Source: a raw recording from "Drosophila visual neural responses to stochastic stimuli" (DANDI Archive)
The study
The authors alter ion channel expression in single cell types of the fly's motion-detection circuit and ask how the timing of the inputs to the direction-selective T4 and T5 cells relates to the speed tuning of motion detection. Tm3 is an excitatory medulla input to T4 (light edges).

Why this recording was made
It is one of many two-photon recordings of Tm3 axons in control flies and flies with RNAi against slowpoke (a potassium channel) or cacophony (a calcium channel), collected to compare response dynamics. Here a living female expresses slowpoke RNAi in Tm3. GCaMP6f in Tm3 axons brightens as calcium rises. There is one fluorescence panel, excited at 930 nm. The session used visual stimuli, but what was shown during this clip, and when, is not stored. Horizontal stripes or uniform flicker are probably stray stimulus light. The clip is an uneventfulness-blind excerpt (raw frames 2897-3676 of 11577): 195 frames, four raw frames averaged in each, about 0.31 s apart, 0 to 59.69 s, assuming the stated 13 Hz. Stored frames appear motion-corrected, so jumps and black margins can occur. Smoothing is 1 px; contrast is fixed and set for this movie only. Scale and orientation are unknown.

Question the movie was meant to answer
Does calcium fluorescence in slowpoke-RNAi Tm3 axons change during a session with visual stimuli and, if so, where and with what time course?

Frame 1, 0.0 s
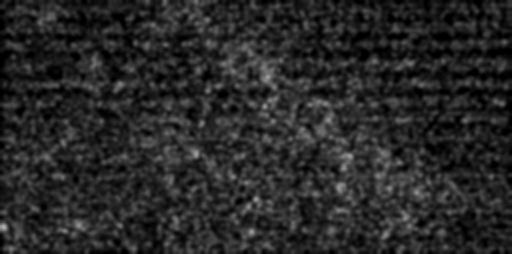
Tm3 neurons carry light-increment signals through the fly's medulla to the dendrites of T4, the first direction-selective cells of the ON pathway. From other work, L1 releases glutamate in the dark and inhibits its ON targets; brightening relieves that inhibition, Tm3 depolarizes, calcium enters its terminals through voltage-gated channels such as cacophony, and acetylcholine excites T4. T4 compares this fast input with slower or spatially offset inputs, so Tm3 timing could influence which speeds T4 prefers.

Slowpoke encodes the BK channel, a potassium channel opened by calcium and depolarization that helps repolarize the membrane. Knocking it down in Tm3 might prolong depolarization and calcium entry, although other channels could compensate; with no control here, this clip cannot test that.

The axons now appear to be at low calcium. GCaMP6f is dim almost everywhere, with only a slightly brighter, patchy oblique band running through the field, probably the layer of Tm3 terminals, whose small clumps may be varicosities of neighbouring columns. Most grain is at the photon-noise level, so individual terminals cannot be separated confidently. The stripes across the upper field are probably stray stimulus light, hinting that a stimulus may be on, but they do not report calcium.

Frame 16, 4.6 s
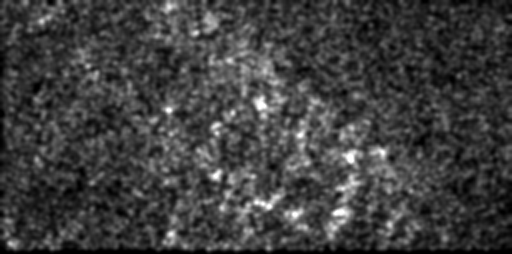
Tm3 axons now load with calcium, probably driven by the stimulus. GCaMP6f stayed near the noise until about 3.4 s, a few clumps stood out at 3.7 to 4.0 s and weakened at 4.3 s, and by 4.6 s many discrete spots and short chains are bright, most strongly in the lower central field and at the lower end of the oblique band. These are probably varicosities of several neighbouring Tm3 cells depolarizing together, with voltage-gated calcium channels opening at their release sites. The active clumps extend well beyond the oblique band, so the terminals occupy a broader area than I first suggested.

The stripes went at 2.8 s and gave way to full-width bands and a fluctuating background, so the stimulus probably changed about 1 s before the first clumps. The background is dimmest at 3.4 s and brightest at 4.6 s, when the terminals brighten most. Stray light alone would not pick out compact clumps; a light increment lifting L1 inhibition fits an ON neuron, although the screen itself is not recorded and a small focal shift could also contribute.

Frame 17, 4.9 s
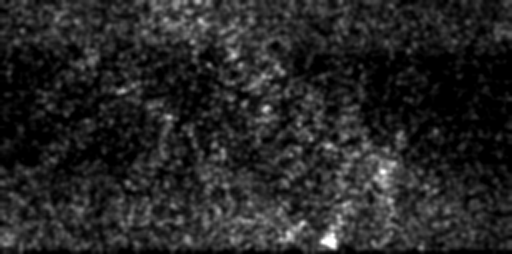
Tm3 terminals shift in the field and keep most of their calcium signal, so this is not a clean decay. The compact clumps and the short chain in the lower central field fade or vanish from their 4.6 s positions, but GCaMP6f summed over the terminal region, above the stray light, falls only by about a fifth. Signal remains at the lower end of the oblique band and in a tight cluster near the lower edge.

Recognizable spots sit lower by roughly the width of one varicosity, so tissue movement smears and displaces the terminals and accounts for much of the apparent loss; some may also have left the focal plane. The background light also drops to less than half as the dark band appears, so part of the fall could be Tm3 losing its ON drive, with channels closing and buffers and pumps clearing calcium; GCaMP6f decays over a few tenths of a second in other neurons. The two causes cannot be separated in one step, and one fall says nothing about slowpoke.

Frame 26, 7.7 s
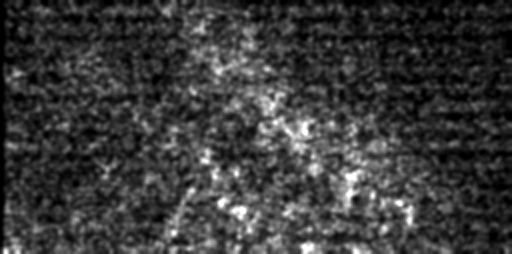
Tm3 terminals stay loaded with calcium while different varicosities dominate at different moments. The lower central chain is bright again by 5.5 s and remains patchily bright through 6.5 s, and at 6.8 s one of its pairs is the strongest of many active spots. Summed over the terminals, GCaMP6f stays at about twice its starting level from 5.5 to 6.8 s, so the quick return makes the loss at 4.9 s more likely movement than calcium clearance.

The terminals dip at 7.1 s, when the background light falls, much as they rose with it at 4.6, 5.5 and 6.5 s. This is what an ON neuron following a flickering stimulus might do. Between 7.4 and 7.7 s, clumps along the oblique band brighten strongly, and a thin process, perhaps an axon shaft or branch, becomes visible beside it. Joint depolarization of neighbouring Tm3 cells could open calcium channels and do this, although the newly resolved process and shifted margins show that movement still brings other axons into the plane. Stripes return at 7.7 s, about 5 s after they went; slowpoke's role is untested.

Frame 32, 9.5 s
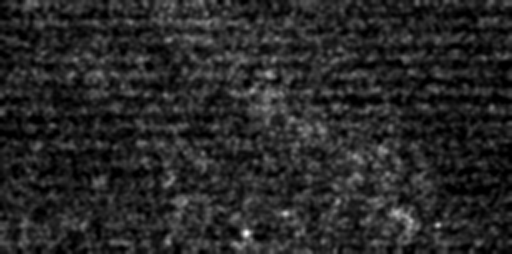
Tm3 terminals lose most of their GCaMP6f signal over this interval, returning close to the dim state seen at the start. About half the total falls in one step between 8.0 and 8.3 s, a smaller amount fades more slowly, and by 9.5 s only a faint haze along the band, one compact spot and a short curved chain remain. The loss is uneven: at 8.3 s one lower central spot stays intense, and several varicosities stand out again at 8.6 s.

The stripes are present throughout, weakest at 8.3 to 8.6 s, and the background light no longer fluctuates strongly. The decline therefore begins within about 0.6 s of a switch to steadier light, as expected if Tm3 loses its fluctuating ON drive, calcium channels close, and buffers and pumps clear calcium. Tissue movement also displaces the terminals at 8.0 to 8.3 s, which exaggerates the first step and may explain the partial return. Reduced BK current might prolong calcium entry, but this mixed decline cannot show that without controls.

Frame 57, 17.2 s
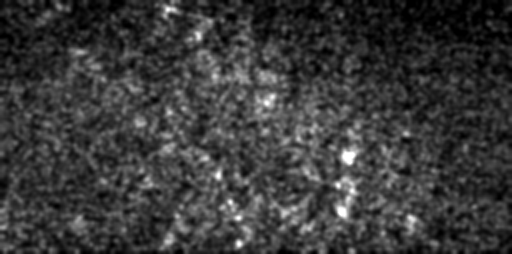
Tm3 varicosities load with calcium again as the flickering light returns, after only about 3 s at baseline. GCaMP6f stays dim from 9.5 s to about 13.2 s. The stripes end at 12.6 s, the background falls almost to black at 13.2 s, and as the light returns small spots appear in the lower central field and at the lower end of the oblique band at 13.5 s. By 13.8 s clumps in both regions and along the band are bright, and the terminal signal is about twice baseline.

Activity then fluctuates rather than waiting for one late rise: it dips with the light at 14.5 and 16.0 s, recovers at 15.1 s, and at 17.2 s the chain at the band's lower end is the brightest structure. Two of its spots lie almost where they were at 13.5 s, which favours calcium entry in place over sideways slippage.

The first rise comes within one or two frames of the light returning, so it is compatible with a fast ON response: L1 inhibition lifts, Tm3 depolarizes, and calcium channels open. Repeated focal shifts are less likely to follow the light this way, though they could contribute. Slowpoke remains untested.

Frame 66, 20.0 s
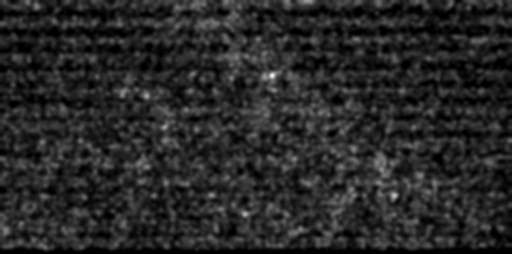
Tm3 varicosities reach a broader active state, then lose calcium signal over about 1.5 to 2 s. By 17.5 to 17.8 s the chain at the lower end of the band is joined by lower central clumps, so terminals of several Tm3 cells are probably loaded together. Many remain bright at 18.2 s, fewer at 18.5 s; by 19.1 s mainly chain spots persist, and by 19.7 s these too are nearly gone.

Those chain spots stay almost in place while they dim, so this is the best candidate so far for calcium falling in the same terminals, probably as channels close and pumps and buffers clear it. At 20.0 s the terminals do shift, as the margin at the lower edge suggests, so the last dimming is partly movement.

Stripes return between 17.5 and 17.8 s, while GCaMP6f is still at its peak, and the fall begins within about 0.6 s, as it did after 7.7 s. Both falls therefore follow a switch from fluctuating to steadier light. The decline outlasts typical GCaMP6f decay in other neurons, but staggered activity could explain that without prolonged calcium entry from slowpoke knockdown.

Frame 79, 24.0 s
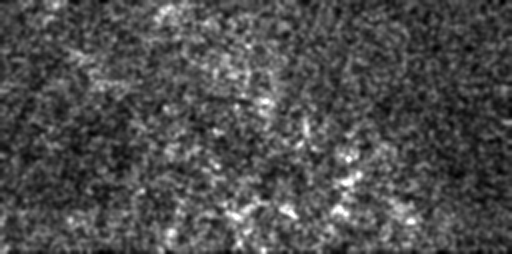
Tm3 varicosities load with calcium again almost as soon as the stripes go. GCaMP6f stays near baseline through 22.5 s; the isolated lower central spots at 22.2 s are no brighter than the usual grain. At 22.8 s, the first frame without stripes, faint clumps appear along the oblique band and in the lower central field. They weaken at 23.1 s, return at 23.4 s, and at 24.0 s terminals at the band's lower end and across the lower central field are bright together, consistent with several Tm3 cells depolarizing and opening calcium channels.

The background light rises at 22.8 s, falls, rises again, nearly vanishes at 23.7 s and jumps to its highest level so far at 24.0 s. Clumps that stay faintly visible in the dark at 23.7 s show that their signal is GCaMP6f rather than stray light, and their strong brightening comes with the light step. This fits a fast ON response, with L1 inhibition relieved at a bright transition, better than the slow lag I inferred earlier.

A short thin process newly resolved beside the band suggests that focus still contributes. Nothing here isolates slowpoke's role.

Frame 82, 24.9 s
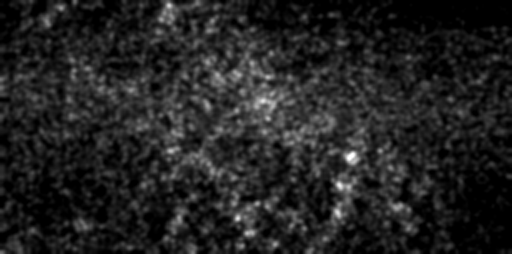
Tm3 varicosities probably reach the top of this calcium rise at 24.3 s, then most lose signal. The terminals at the lower end of the oblique band fill in as a nearly continuous chain, and clumps light up along the band, as expected if several columns are depolarized together. By 24.9 s the higher clumps have merged into haze and the chain is reduced to a few spots.

The path between is not a smooth decay. The chain's brightest varicosity almost disappears at 24.6 s and returns in the same place at 24.9 s, while a neighbouring spot stays bright through the dip and then fades. Calcium could fall and re-enter separately in each terminal, but such opposite changes within 0.3 s fit a brief focal shift better. The darker background at 24.9 s suggests less stray light, which cannot explain the varicosity's return. Clearance speed, and so any slowpoke effect, cannot be read here.

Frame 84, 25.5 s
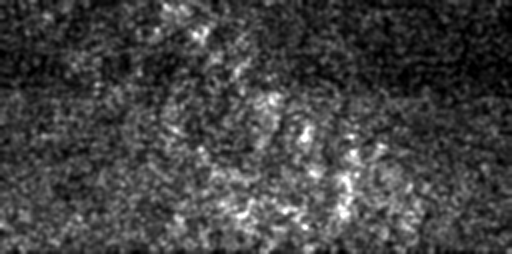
Tm3 terminals have not settled back to low calcium: many varicosities regain GCaMP6f signal by 25.2 s, and the active set shifts by 25.5 s. The chain at the lower end of the oblique band and the lower central clumps brighten first. The chain's brightest varicosity then weakens slightly almost in place, while its lower part stays bright and an elongated clump appears beside it within the band.

The recovery comes together with the background light, which climbs from low at 24.9 s to high at 25.2 s. Renewed ON drive would relieve L1 inhibition, depolarize Tm3 and reopen calcium channels, so the terminals are probably following the fluctuating stimulus. The light cannot by itself explain one varicosity dimming as others appear; calcium entry may be staggered between cells that view different points, or small focal shifts may bring other parts of the arbors into view.

A full-width dark band at 25.5 s follows the recovery, so it cannot have triggered it. Any slowpoke effect remains untested.

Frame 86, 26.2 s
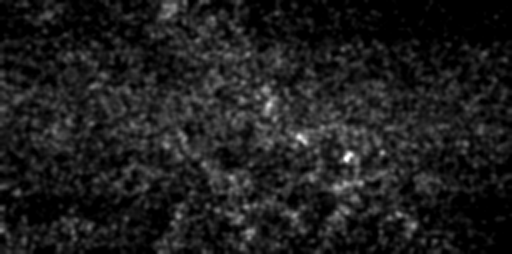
Most Tm3 varicosities lose GCaMP6f signal abruptly by 26.2 s, after staying active through 25.8 s. The lower central terminals and the lower part of the chain at the oblique band's end are still bright at 25.8 s, then fade together within one 0.3 s step, and the summed terminal signal drops by about two-fifths. The chain's upper spot, the elongated clump beside it and a weaker clump higher in the band persist.

Those survivors stay close to their 25.8 s positions, so large sideways slippage is unlikely. The stimulus light fell at the same time to less than half, so the likeliest reading is that Tm3 loses its ON drive: L1 again inhibits it, calcium channels close, and buffers and pumps lower calcium in most terminals while a few lag. A tilt or small change in focus could also spare some varicosities.

Stray light adds to the image but was not the signal itself, since the chain's upper spot survives while its lower part fades. One step gives no usable decay time and no test of slowpoke knockdown.

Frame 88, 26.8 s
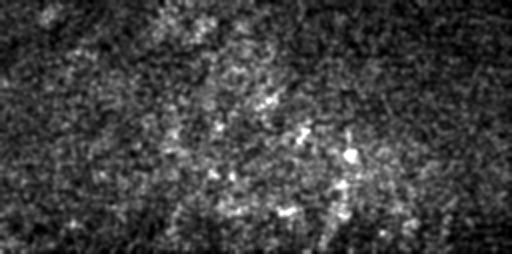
Tm3 varicosities stay low or fall a little further at 26.5 s, then many brighten together by 26.8 s. The upper spot of the chain at the oblique band's end, a survivor at 26.2 s, almost vanishes and returns in nearly the same place, larger and brighter. The lower chain and lower central terminals also come back, and clumps brighten higher in the band.

The stimulus light probably shapes this dip: the background was lowest at 26.2 s, recovers to about its average at 26.5 s and becomes bright at 26.8 s. Terminals that lost their drive in the dark frame would still be low one frame later, then reload as the ON input returns; GCaMP6f can rise this quickly. This restores calcium as a good explanation for the broad fall and rebound.

The upper spot's loss one frame after most others is harder to explain by light alone. It may have cleared its calcium later, or a brief focal excursion may have blurred it. The neighbours' stable positions argue against a large movement, but no decay constant or slowpoke effect can be read from this dip.

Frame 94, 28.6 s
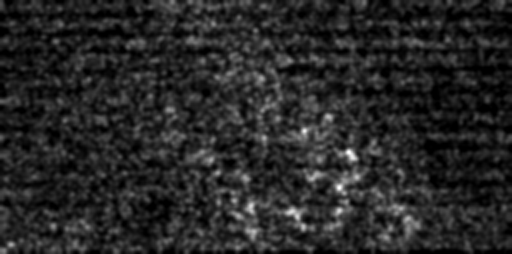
Tm3 varicosities probably reach their broadest calcium load so far at 28.0 s, then decline over about 0.6 s. After slight dimming at 27.1 to 27.4 s, the upper spot of the chain at the oblique band's end stays bright, and the lower chain recovers by 27.7 s. At 28.0 s, clumps along the band and across the lower central field light up together, as expected if several Tm3 cells open their calcium channels at once.

Many of the same clumps are dimmer at 28.3 s and weaker still at 28.6 s, close to their earlier positions. This graded loss fits channel closure with buffering and extrusion, and its speed is plausible for GCaMP6f, though a focal sweep could mimic it.

Stripes return at 27.7 s, about 5 s after they went, and persist through the fall. The sequence repeats that after 7.7 and 17.5 s: terminals are at their strongest as the stripes reappear, then fall as the light stays steadier. The switch itself may deliver a last ON transient before the drive ends. Without controls, the decline cannot reveal a slowpoke effect.

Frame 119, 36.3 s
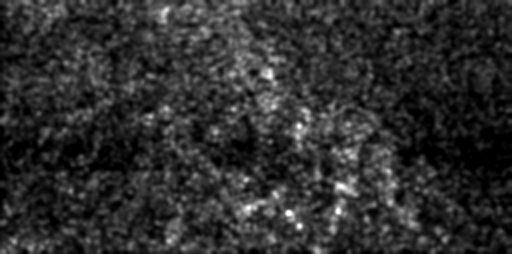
Tm3 varicosities reload with calcium as soon as the flickering light returns, after about 3 s at low calcium. GCaMP6f has sunk to a faint haze along the oblique band by 29.8 s, so the fall from 28.0 s ends near baseline, which makes real clearance more likely. Stripes persist through 32.6 s. They are gone at 32.9 s, when the background brightens, and in that frame clumps already stand out along the band; by 33.2 s the band and the chain at its lower end are bright, at about twice the baseline signal.

The terminals then ease to a partly active state from 33.8 to 35.1 s, with a few lower central spots still bright, and rise again: the whole chain, including its upper spot, is bright at 35.4 s, and lower central, chain and band clumps are active together at 36.3 s. They return at or near earlier positions, so the same terminals probably reload. Brief movement at 34.8 to 35.1 s adds to the unevenness.

The rise within one frame of the light change fits an ON neuron freed from L1 inhibition, and the lag of seconds I inferred before no longer applies. Slowpoke's role remains untested.

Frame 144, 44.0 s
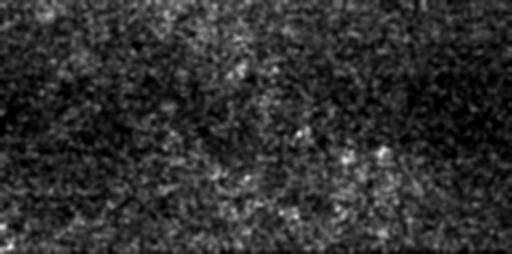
Tm3 varicosities peak broadly at 37.2 s and again at 37.8 to 38.2 s, fall to near baseline, and then begin another reload. At 37.5 s the lower central pair is briefly weak and the chain's upper varicosity is the brightest, but by 37.8 s the band, the chain and the lower central terminals are bright together. About two-fifths of the summed signal goes by 38.5 s, and the rest fades by about 40.0 s, as expected if calcium channels close and buffers and pumps clear calcium.

Stripes return at 37.8 s, during the peak, and persist to 42.5 s while the terminals are quiet. They are gone at 42.8 s; the background nearly goes dark at 43.1 s, and as it brightens the upper chain varicosity and several others reload by 43.4 to 43.7 s, then weaken by 44.0 s. The upper spot returns almost in its old place, which favours renewed calcium entry in the same terminal.

Stripe returns near 7.7, 17.5, 27.7 and 37.8 s give a cycle of about 10 s, half fluctuating and half steadier light. Tm3 calcium is high in the first half and falls soon after the second begins. Slowpoke's role remains untested.

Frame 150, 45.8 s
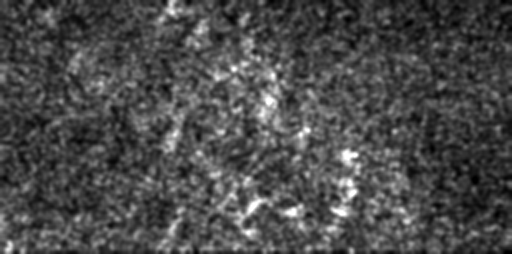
Tm3 varicosities probably turn the partial reload into a broad calcium rise spread over about 1.5 s. The background light and the terminals are both low at 44.3 s. The upper spot of the chain at the oblique band's end stays almost in place and brightens by 44.6 s. The rest of the chain follows, and by 45.2 s it is nearly continuous, with clumps lit higher in the band. At 45.8 s lower central terminals are strongly active too, as expected if neighbouring Tm3 cells depolarize and open calcium channels at slightly different times.

The rise is uneven: the chain blurs at 44.9 s, its middle weakens at 45.5 s, and a varicosity beside its upper spot, bright at 44.0 s, is lost by 45.8 s. Small focal shifts could produce such exchanges. The chain's upper spot stays bright at 45.5 s as the background falls, so stray light is not its signal, and the broadest activation comes with a strong light increase at 45.8 s.

Another rise following the loss of stripes strengthens the roughly 10 s stimulus cycle. Tm3 may also be following the light changes within it; slowpoke's role remains untested.

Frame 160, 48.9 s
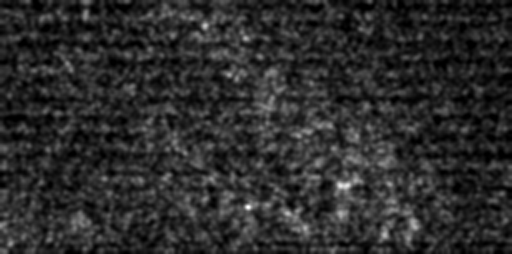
Tm3 varicosities stay in a broad active state with three calcium peaks, then fall almost to baseline after the stripes return. The terminals are bright together at 46.2 s, soon after the light step at 45.8 s. The lower central ones fade by 46.5 s, and the chain's upper spot weakens gradually, to its lowest at 47.1 s, without leaving its place. At 47.4 s, as the background brightens, clumps along the oblique band and below it are bright again. Renewed depolarization across several Tm3 cells fits this sequence, with focus perhaps adding to the exchange among spots.

Stripes are back by 47.7 s, as the roughly 10 s cycle predicted, and the chain and lower central varicosities peak once more at 48.0 s. The lower central ones weaken by 48.3 s, the chain lags, and by 48.9 s only faint spots remain. This repeats the falls after 17.8, 28.0 and 38.2 s, so a stimulus-locked end to calcium entry, followed by buffering and extrusion, now looks likelier than chance focal drift. The steadier light of the striped phase probably drives Tm3 less. Without controls, slowpoke's effect on the decay remains untested.

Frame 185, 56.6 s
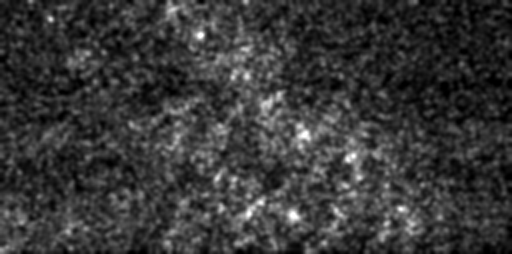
Tm3 terminals sit at low calcium for roughly 3.5 s, then several probably load together within a frame or two of the light change. GCaMP6f stays near baseline while the stripes persist to 52.6 s, and still does at 52.9 s, the first frame without them. At 53.2 s the background brightens and lower central varicosities stand out; by 53.5 s these, the chain and clumps of the oblique band are bright, at about twice the baseline signal.

The terminals remain visible across a dark band at 54.2 s, so their signal is not stray light. They ease to about 54.8 s and climb again: by 55.4 s the lower central terminals, the chain and the band are bright together. At 56.6 s the middle and lower chain have weakened, but a lower central varicosity, the chain's upper spot and a band clump remain almost in place, favouring repeated calcium entry into the same terminals.

Rises have now followed each stripe loss at 10 s intervals, within about 1.2 s and usually sooner, so a fast ON response is plausible. Stimulus-evoked movement could also repeat, and the exchange among weaker spots suggests focus contributes. Slowpoke's role remains untested.

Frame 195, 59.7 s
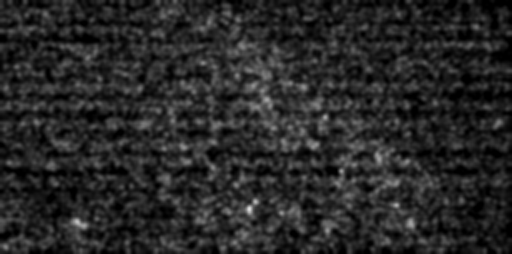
Tm3 varicosities dip, reload strongly, then return close to low calcium over about 1.5 s. GCaMP6f weakens through 57.5 s as the background light falls. At 57.8 to 58.2 s the oblique band, chain and lower central terminals are bright together, consistent with several Tm3 cells depolarizing at once. The chain's upper spot returns, larger, where it dimmed, so the same terminal probably reloads. Most clumps then dim by 59.1 s, and by 59.7 s only haze and isolated spots remain, as expected if channels close and buffers and pumps clear calcium. At 58.8 s the upper spot is faint while a lower clump is brightest, so terminals clear unevenly or focus still contributes.

Stripes are back at 57.8 s, in the frame of this burst. In all six cycles the terminals are strong as the stripes return and fall within the next 2 to 2.5 s, so the switch probably ends the drive after a last ON transient. Across the clip, Tm3 calcium cycles every 10 s in shared and local varicosities. Stimulus-evoked movement remains possible, and slowpoke's effect cannot be judged without controls.

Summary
Tm3 axons carry light-increment signals to T4: depolarization opens calcium channels, terminals release acetylcholine, and BK channels, reduced here by slowpoke RNAi, normally help repolarize the membrane. From other work, Tm3 calcium rises selectively to light increments after L1 inhibition is relieved (PMC6845231), and T4 compares the timing of this and other inputs.

GCaMP6f reports low calcium at first (0.0 s). Varicosities then brighten in six episodes: about 3.7 to 9.2 s, 13.5 to 19.4 s, 22.8 to 29.2 s, 32.9 to 39 s, 43.4 to 49.2 s and 53.2 to 59.1 s. Between them the terminals return to baseline for about 3 to 4 s.

The episodes follow the light. Stripes end at 2.8, 12.6, 22.8, 32.9, 42.8 and 52.9 s and return about 5 s later. While they are absent the background, probably stray stimulus light, fluctuates irregularly; while present it is steadier, with nearly the same mean. Many Tm3 terminals load together, but individual varicosities peak at different moments. Tissue movement displaces them briefly, as at 4.9, 8.0, 20.0 and 34.8 s.

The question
Yes for whether, where and roughly when; no for slowpoke's part. GCaMP6f changes in compact varicosities at the lower end of the oblique band, along it and in the lower central field. The signal leaves baseline 0 to 1.2 s after the stripes go, depending on when the light first brightens. It averages about twice baseline midway through the fluctuating phase and nearly three times baseline as the stripes return. It then falls by about half in roughly 0.3 to 0.4 s and reaches baseline in about 2 to 2.5 s.

The light cycle probably causes this, but the stimulus record is missing, and focus and a frame interval of 0.31 s prevent reliable decay constants. Clips from two other slowpoke-RNAi flies and one cacophony-RNAi fly show the same 10 s cycle, with differing strength. One control clip stays nearly flat for about 45 s and then rises, so single flies differ too much to attribute anything here to the knockdown.

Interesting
1. Fluctuating light drives Tm3 although its mean, judged from stray light, hardly differs from the steadier phase (about 25 and 24 arbitrary units). An ON neuron that responds more to increments than to decrements would do this. Confidence is moderate to high for the link to the cycle, moderate for rectification. Aligning many cycles to the stimulus log would test it.

2. Within the fluctuating phases, terminal signal tends to rise and fall with the background light in the same frame (correlation about 0.6, or about 0.5 without the darkest frames). Several abrupt dips and rebounds, as at 26.2 to 26.8 s, may therefore be calcium following light, with movement as a partial cause. Confidence is moderate. A calcium-insensitive marker in Tm3 and faster imaging would separate them.

3. Calcium builds over each fluctuating phase and peaks at or just after the stripes return. Residual calcium, slow changes in circuit gain, or an ON transient at the switch could do this. Reduced BK current might add to it, but that is a guess. Confidence in the build-up is moderate and in any cause low. Comparing many control and knockdown flies under the same stimulus would help.

